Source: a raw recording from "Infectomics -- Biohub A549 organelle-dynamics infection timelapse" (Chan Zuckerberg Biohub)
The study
Live human lung adenocarcinoma A549 cells carrying fluorescent reporters are imaged in 3D over time on Mantis, a combined label-free and light-sheet microscope. With this marker, the archive has Zika virus fields (MOI 5, 45 fields, five wells) and uninfected control fields (9 fields, well A2).

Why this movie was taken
It is one of many fields in a collection on organelle dynamics during infection, not chosen for what it shows. This well received Zika virus at MOI 5. Left panel: light-sheet fluorescence, green = SEC61B (endoplasmic reticulum), magenta = pAL17 (viral infection reporter). From general knowledge, not the record, such flavivirus sensors are anchored in the endoplasmic reticulum and move into the nucleus when cut by the viral protease. Right panel: label-free phase of the same field, one plane. 57 frames, 30 min apart, from 5 h to 33 h after infection (taking the archive's 'hours post perturbation' as the first frame); 0.260 µm per pixel. Nine frames are empty and shown black. Fluorescence is a projection that may not span the cells' whole depth, shown with gamma 0.7 and fixed contrast; the brightest parts can saturate. Bleaching, drift and focus are uncorrected.

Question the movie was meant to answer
Do the distribution of the endoplasmic reticulum marker, the infection reporter signal and cell shape change over time after Zika virus is added, and if so when and in which cells?

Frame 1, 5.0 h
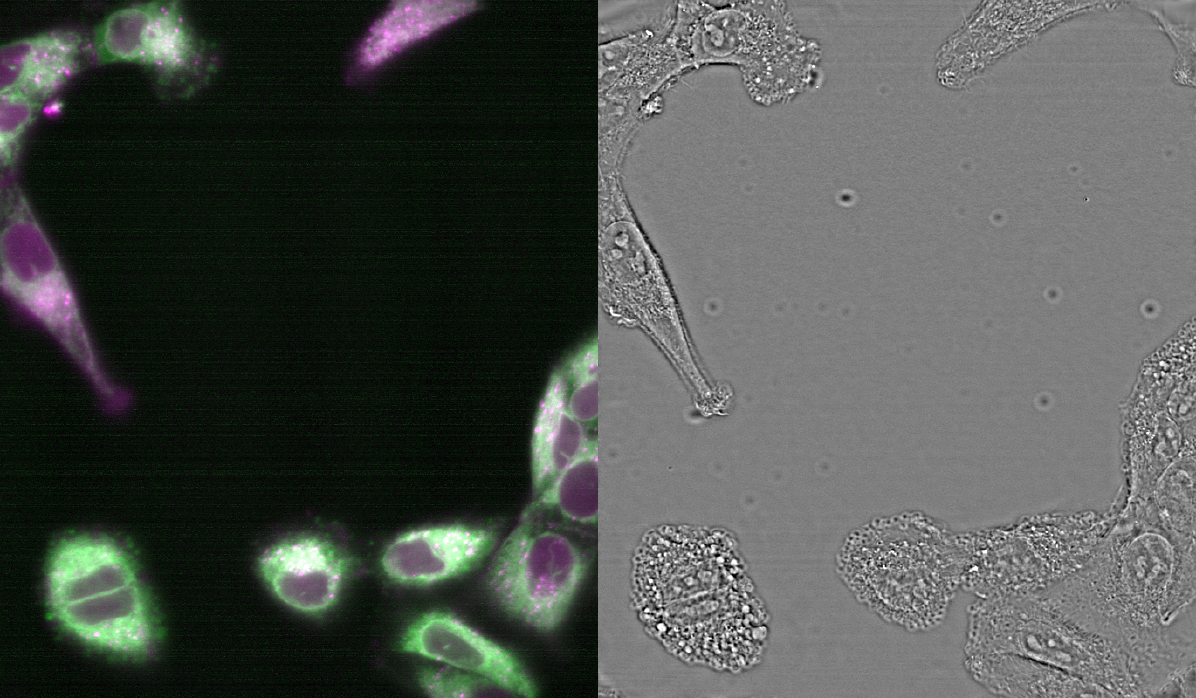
These A549 cells carry two reporters that both depend on the endoplasmic reticulum (ER). SEC61B, part of the channel that threads new proteins into the ER, labels the membrane network, including the nuclear envelope. Zika virus translates its polyprotein on this membrane, and in other work it gathers the ER into replication compartments beside the nucleus (PMC10754076). The viral protease NS2B-NS3 cuts there too; if pAL17 is the usual kind of sensor, cutting would release its fluorescent part into the nucleus (PMC5850402). The movie therefore asks whether ER rearrangement, protease activity and cell shape change together, cell by cell.

At 5 h the cells are attached and mostly spread, with no obvious rounding or death. SEC61B fills the cytoplasm and rims the nuclei, and several cells already have a dense juxtanuclear patch, which may simply be thick, ER-rich cytoplasm. Two nuclei in the lower left face each other across a straight, ER-lined seam that shows in phase too, so they probably belong to two closely apposed cells, perhaps sisters, though one binucleate cell is possible.

The sensor lies in the cytoplasm and in puncta, but several nuclei, notably in the elongated cell and the cell cluster, already contain a diffuse signal. Most hold only about half to two-thirds of the cytoplasmic level, a baseline that uncut leakage could explain, so each cell's later nuclear rise matters more than its starting level.

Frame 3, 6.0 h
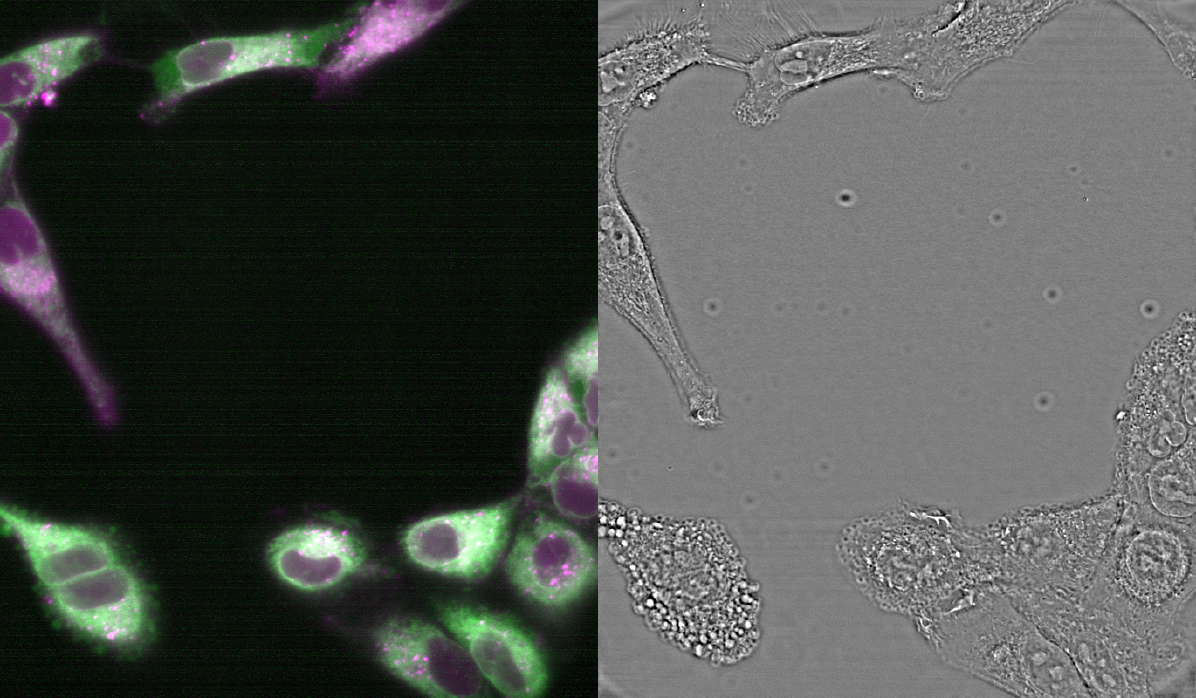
The cells spent this hour migrating and changing shape, with no clear sign yet of viral protease activity. The broad cell at the upper edge drew out into a spindle, pointed at 5.5 h and touching its sensor-rich neighbour by 6 h. SEC61B-labelled ER filled the lengthening body, as expected if the network is pulled along microtubules as cells extend. The apposed pair of nuclei also shares a margin that pushed out an ER-filled process, so the pair remains motile despite the many small round blebs that have studded its edge since 5 h.

In the small cell at the free edge of the lower group, the nucleus became kidney-shaped around its dense ER patch. Zika-infected cells can look like this in other work, but the patch was there at 5 h, and crowding by the centrosome and Golgi during migration is at least as likely this early. A cluster cell's nucleus also looks more lobed.

No nucleus shows a convincing, sustained sensor rise, and the sensor puncta mostly just shift position.

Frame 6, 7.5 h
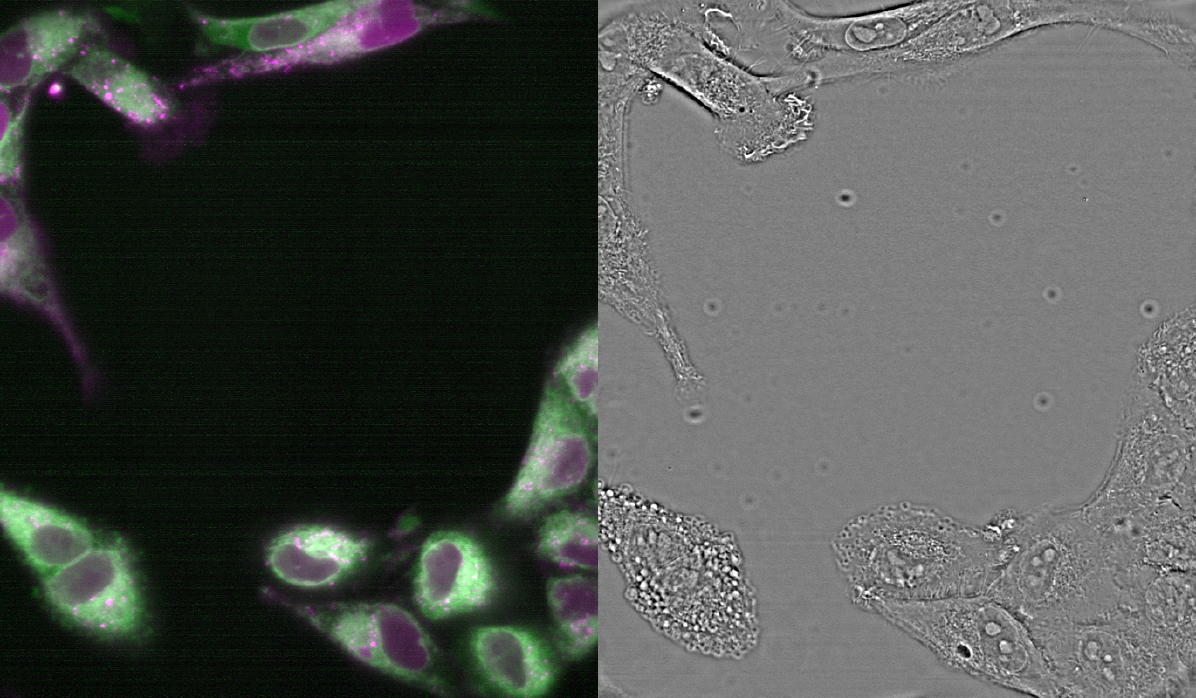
A cell in the right-hand cluster divided, so at least this cell could still complete mitosis early after virus addition. At 6.5 h it rounded up and became strongly refractile. Its nuclear sensor signal gave way to a dark centre ringed by SEC61B-labelled ER and sensor puncta, as expected when the nuclear envelope opens and condensed chromosomes exclude both. By 7 h two daughters had separated, each with some puncta and a sensor-filled nucleus; by 7.5 h they had flattened. Such rapid nuclear refilling suggests that a soluble, probably importable sensor pool already existed; it does not show new protease cleavage.

The neighbouring lobed nucleus became oval by about 7 h, so its lobing was transient, whereas the kidney-shaped nucleus persists beside its ER patch. In the blebbed pair, the two nuclei slid past each other along their seam, which favours two nuclei, probably in separate cells.

Migration continues: the two upper-edge cells slid alongside each other, and a ruffling cell advanced into the gap. No non-dividing cell shows a clear nuclear sensor rise.

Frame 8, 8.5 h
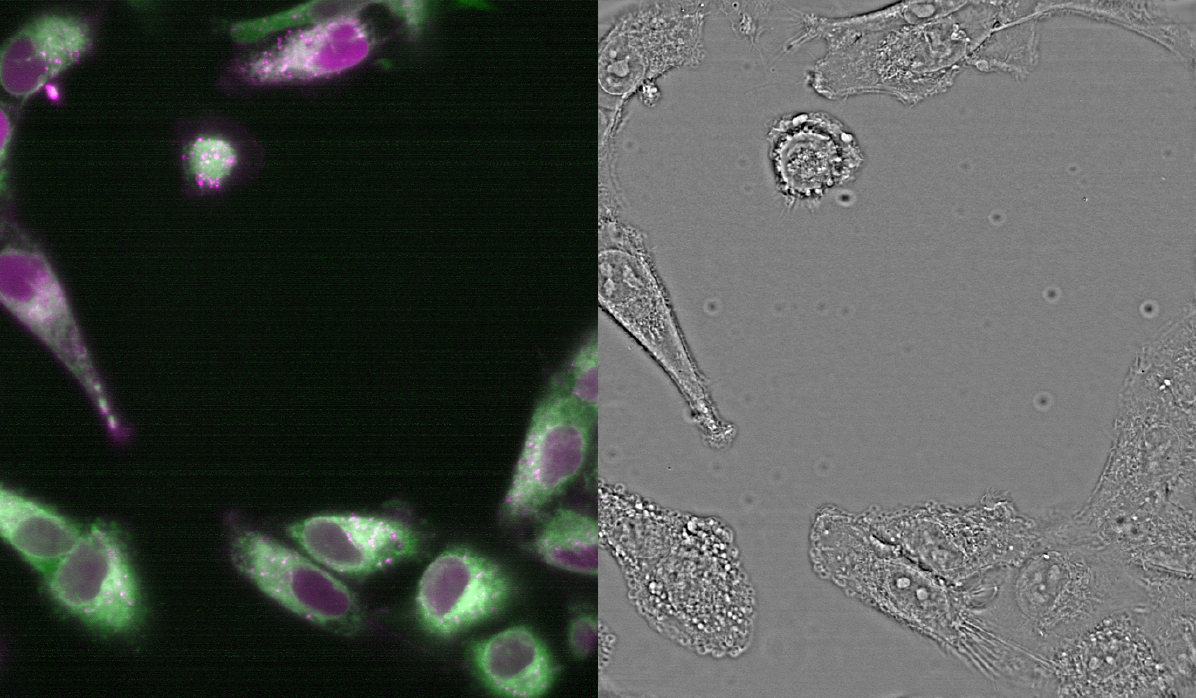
The cells are still mainly reorganising for migration, and one has abruptly contracted. The ruffling cell broke away from its neighbours: at 8 h it trailed a narrow tail, with its nucleus at the rear and SEC61B-labelled ER and sensor puncta packed behind two leading ruffles. By 8.5 h it had rounded into a compact body with a thin skirt. Release of the tail and actomyosin contraction probably explain this, though mitotic entry or early death remain possible. No nucleus is distinguishable under its dense ER, so its sensor state is unreadable.

The elongated cell advanced its process, and its nucleus and cell body followed. SEC61B formed bright segments near the tip, probably ER squeezed into the narrow shaft.

In the lower group, one cell slid past its neighbour, leaving retraction fibres behind. That neighbour's kidney-shaped nucleus became oval by 8.5 h, favouring reversible crowding over lasting viral remodelling. No clear, sustained nuclear sensor rise has appeared.

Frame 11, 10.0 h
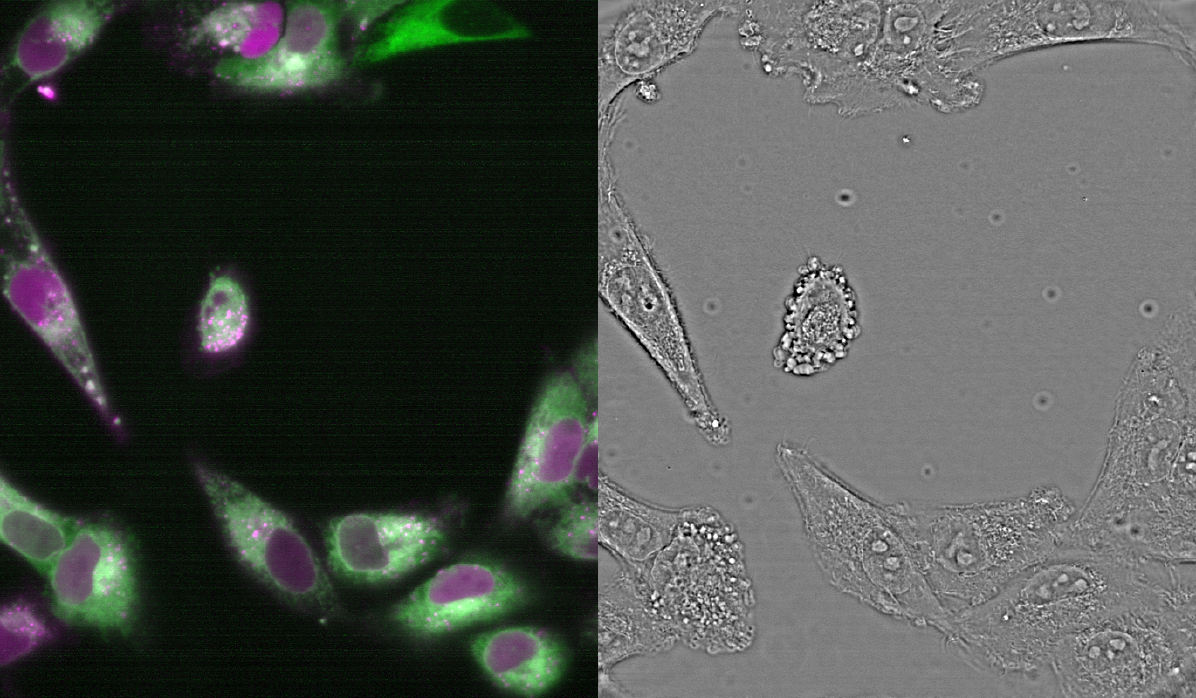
The viral protease has probably become active in several cells, because the sensor is moving from cytoplasm into nuclei. In the lower-group cell with an ER crescent beside its nucleus, the nuclear sensor climbed from roughly 0.7 of the cytoplasmic level at 8.5 h to 0.9 at 9.5 h and 1.2 at 10 h, and the nucleus itself brightened. The upper cell of the right-hand cluster, the upper-edge sensor-rich cell and the lower cell of the blebbed pair moved the same way. None of them divided, so refilling after mitosis cannot explain it. In other work an ER-anchored Zika protease sensor first reached A549 nuclei at 8 to 9.5 h (PMC5850402). The kidney-nucleus cell and the elongated lower-group cell stay near half, so onset differs between neighbours.

The contracted cell has resumed migrating, which argues against mitotic entry. At 9.5 h it was teardrop-shaped, with a ruffling front and retraction fibres behind; by 10 h it had compacted again with a bleb-like margin, about 40 µm from its 8.5 h position. Its nucleus is still unclear.

The long left-margin cell's tip stalled while its nucleus moved forward and its rear thinned into a beaded, ER-containing tail. In the blebbed pair a visible boundary now separates a smooth cell from a blebbed one.

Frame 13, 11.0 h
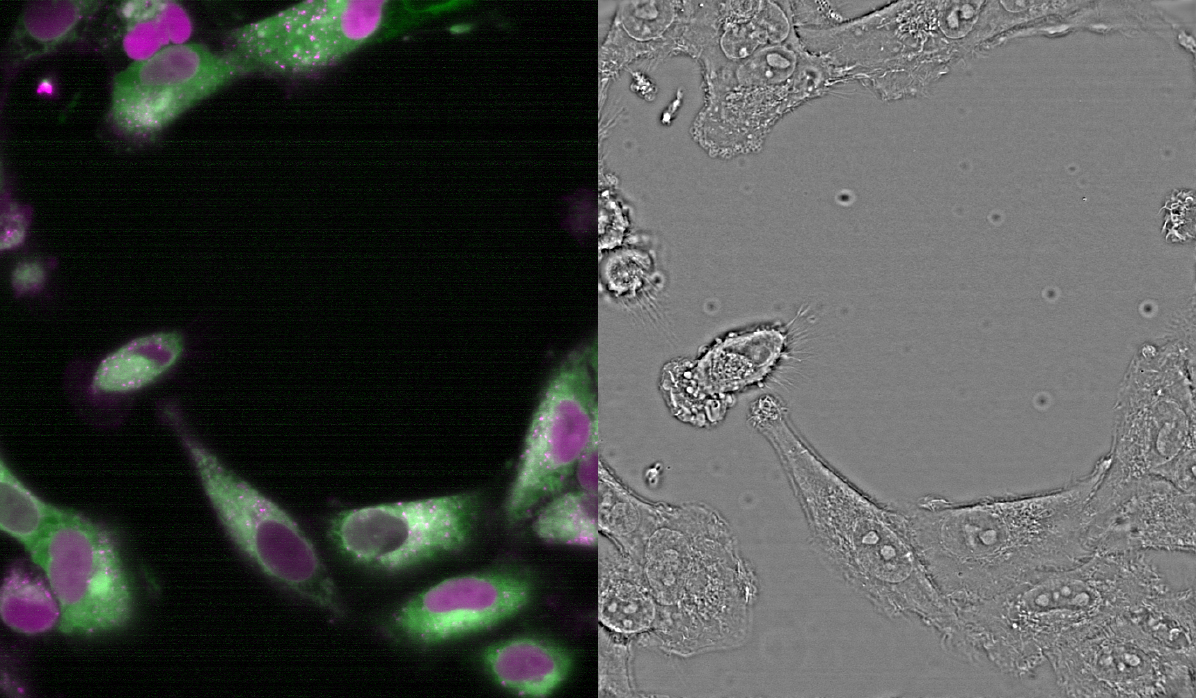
Sensor is shifting further into nuclei, and more cells have joined. By 11 h the nucleus of the crescent-ER cell holds about 1.6 times the cytoplasmic level, its lower neighbour about 1.5, the lower cell of the blebbed pair about 1.4, and the upper-edge sensor-rich nucleus, now bilobed, above 2. Several of these nuclei brightened while their cytoplasm dimmed, which bleaching cannot do, so progressive viral cleavage is the best reading. The nearby indented nucleus, oval again, stays at about half, and so does the migrating cell's.

That cell is now migrating directionally, making early death unlikely. Its blebbed margin gave way to a broad ruffling front, with its nucleus at the rear and retraction fibres behind. Faint sensor extends into the front beyond SEC61B-labelled ER, so some sensor is soluble even there; a sustained rise says more than a modest level.

The long left-margin cell has probably divided. At 10.5 h its nuclear outline vanished in both sensor and phase and its tip withdrew; by 11 h two rounded bodies with retraction fibres lay in its place.

The lower-group cell extended its process close to the migrating cell. The blebbed cell of the pair smoothed and spread by 10.5 h, so its blebs were reversible.

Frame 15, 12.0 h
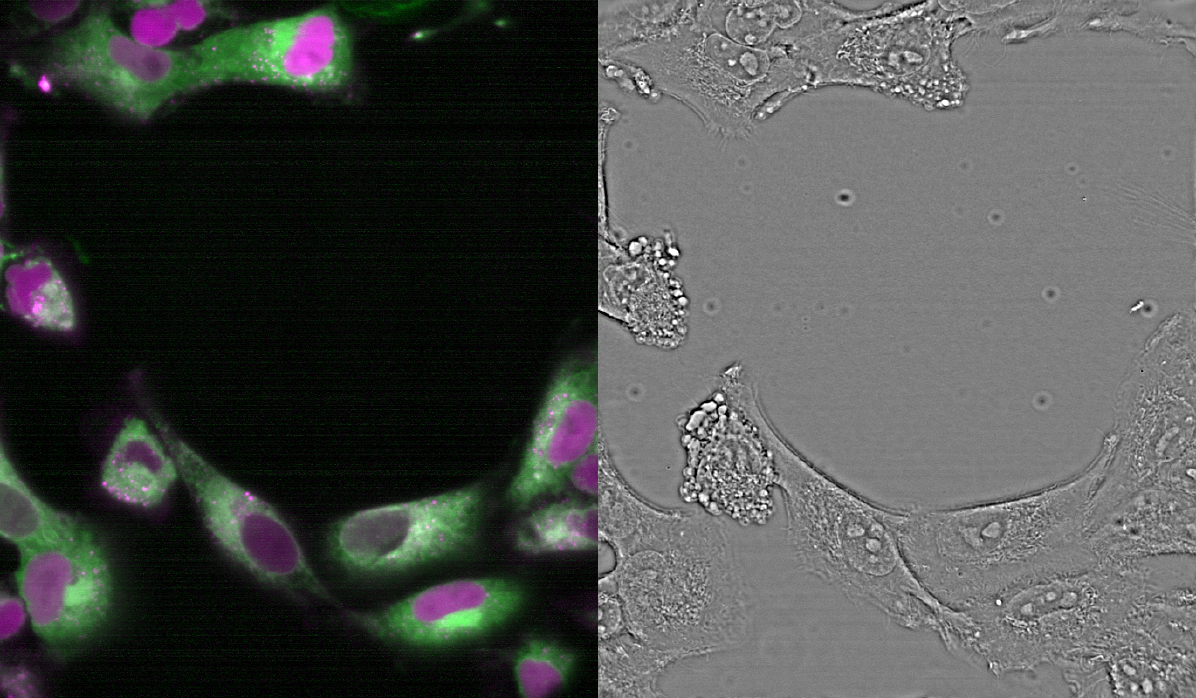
The cells are still cycling rapidly between spreading and contraction, and contact does not stop them. The migrating cell flattened against the lower-group cell's process at 11.5 h, exposing an oval, modestly sensor-positive nucleus, then contracted with a blebbed margin by 12 h. Its nucleus became indented by dense SEC61B-labelled ER within half an hour, supporting mechanical deformation over slow viral remodelling there. The lower-group cell's tip now extends past it.

A cell with a sensor-bright nucleus reappeared at the left margin at 11.5 h where the rounded bodies had been, with a second nucleus just inside the margin; they are probably the two daughters of the long cell. By 12 h the first is irregularly lobed and its edge blebbed; squeezing or early injury could explain this. At the opposite margin, another cell threw out a broad ruffle and withdrew it within an hour, leaving retraction fibres.

A newly arrived upper-edge cell already has about twice as much sensor in its nucleus as in its cytoplasm. Nucleus and cytoplasm brightened together as its body shortened, so this hour's gain is partly thickening, but the imbalance itself points to cleavage. The crescent-ER cell has also reached about 2, while the indented nucleus beside it stays at half.

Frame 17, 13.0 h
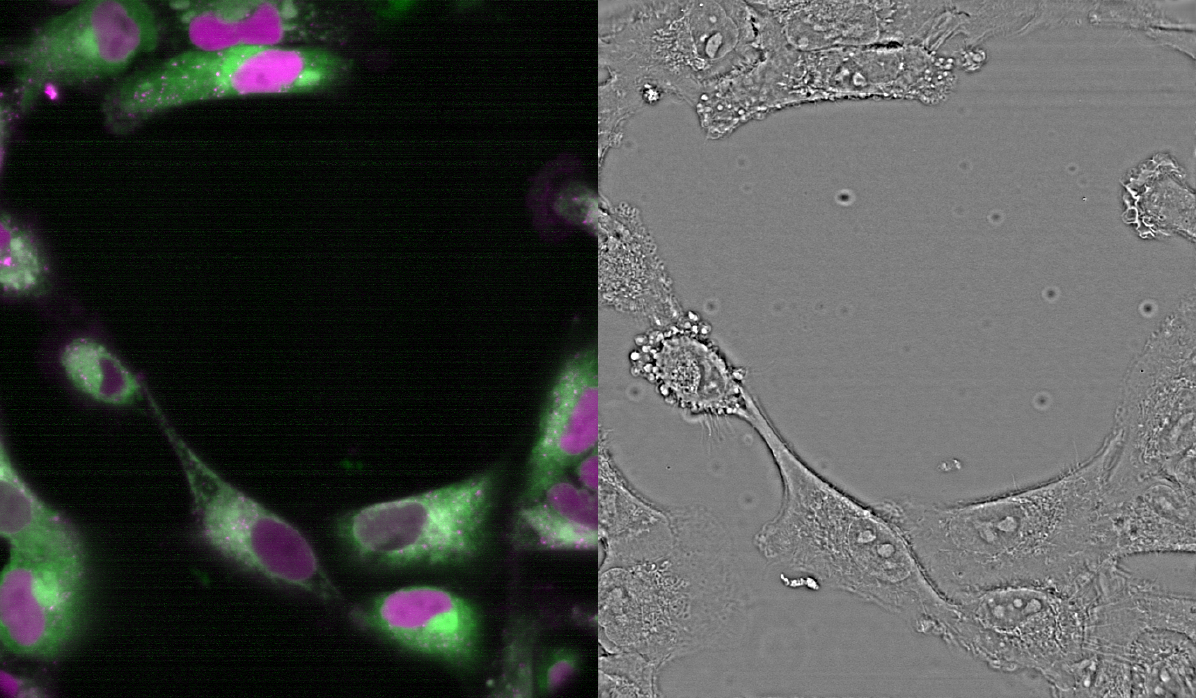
The migrating cell climbed along the lower-group cell's process to its tip, and the two are now joined by a taut strand. The process thinned to a thread still carrying SEC61B-labelled ER, while its tip stayed put and the owner's nucleus shifted slightly away, so cytoplasm probably drained back toward the body under tension. The migrating cell stays blebbed, with retraction fibres behind it and a compressed nucleus still dimmer than its cytoplasm.

The left-margin cell lost its blebs by 12.5 h and then spread toward the migrating cell, which argues against early injury. A ruffling cell entered at the opposite margin; its sensor extends beyond its ER, again suggesting a soluble pool.

The upper-edge cell lengthened again, yet its nucleus rose to about three times the cytoplasmic level. Thickening cannot be the sole explanation, so protease cleavage is probable. In the lower group, the ER crescent gathered into a compact juxtanuclear mass as its cell shortened, in a cell whose nucleus has held more sensor than its cytoplasm since 10 h. Crowding could contribute, but ER condensation with protease activity fits viral remodelling. Its neighbour with the oval nucleus has just begun to shift, from about half to 0.7.

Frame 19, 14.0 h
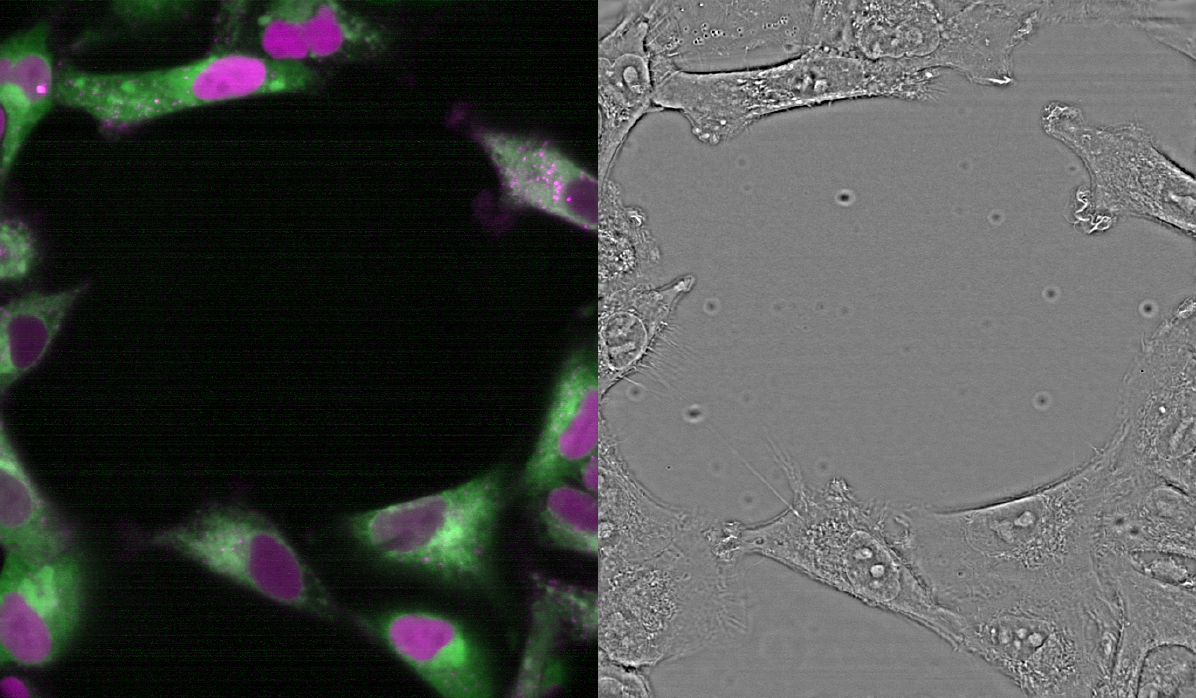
The strand joining the migrating cell to the lower-group cell has given way, and both cells recovered quickly, suggesting it was a stretched adhesion rather than lasting fusion. By 13.5 h the migrating cell had lost its blebs and spread, with only a thin tether remaining. By 14 h it had pulled toward the left margin, trailing retraction fibres. Its nucleus, compressed at 13 h, became a smooth oval whose sensor now matches its fading cytoplasm. The lower-group cell withdrew its process, leaving long fibres pointing toward the lost contact, and now ruffles at a shorter tip; SEC61B-labelled ER retreated with it.

The cell entering opposite split its leading edge into two ruffles, probably competing fronts. Its sensor puncta are bright, but its nucleus remains modest.

The upper-edge cell lengthened further and its nucleus kept two to three times the cytoplasmic level, as sustained cleavage would predict. Its neighbour slid the other way, its strongly sensor-positive nucleus more deeply bilobed. The lower-group cell with the ER mass is the clearest case: its nucleus now exceeds its cytoplasm about threefold, although the mass looks less compact, so sensor redistribution is more durable than ER shape.

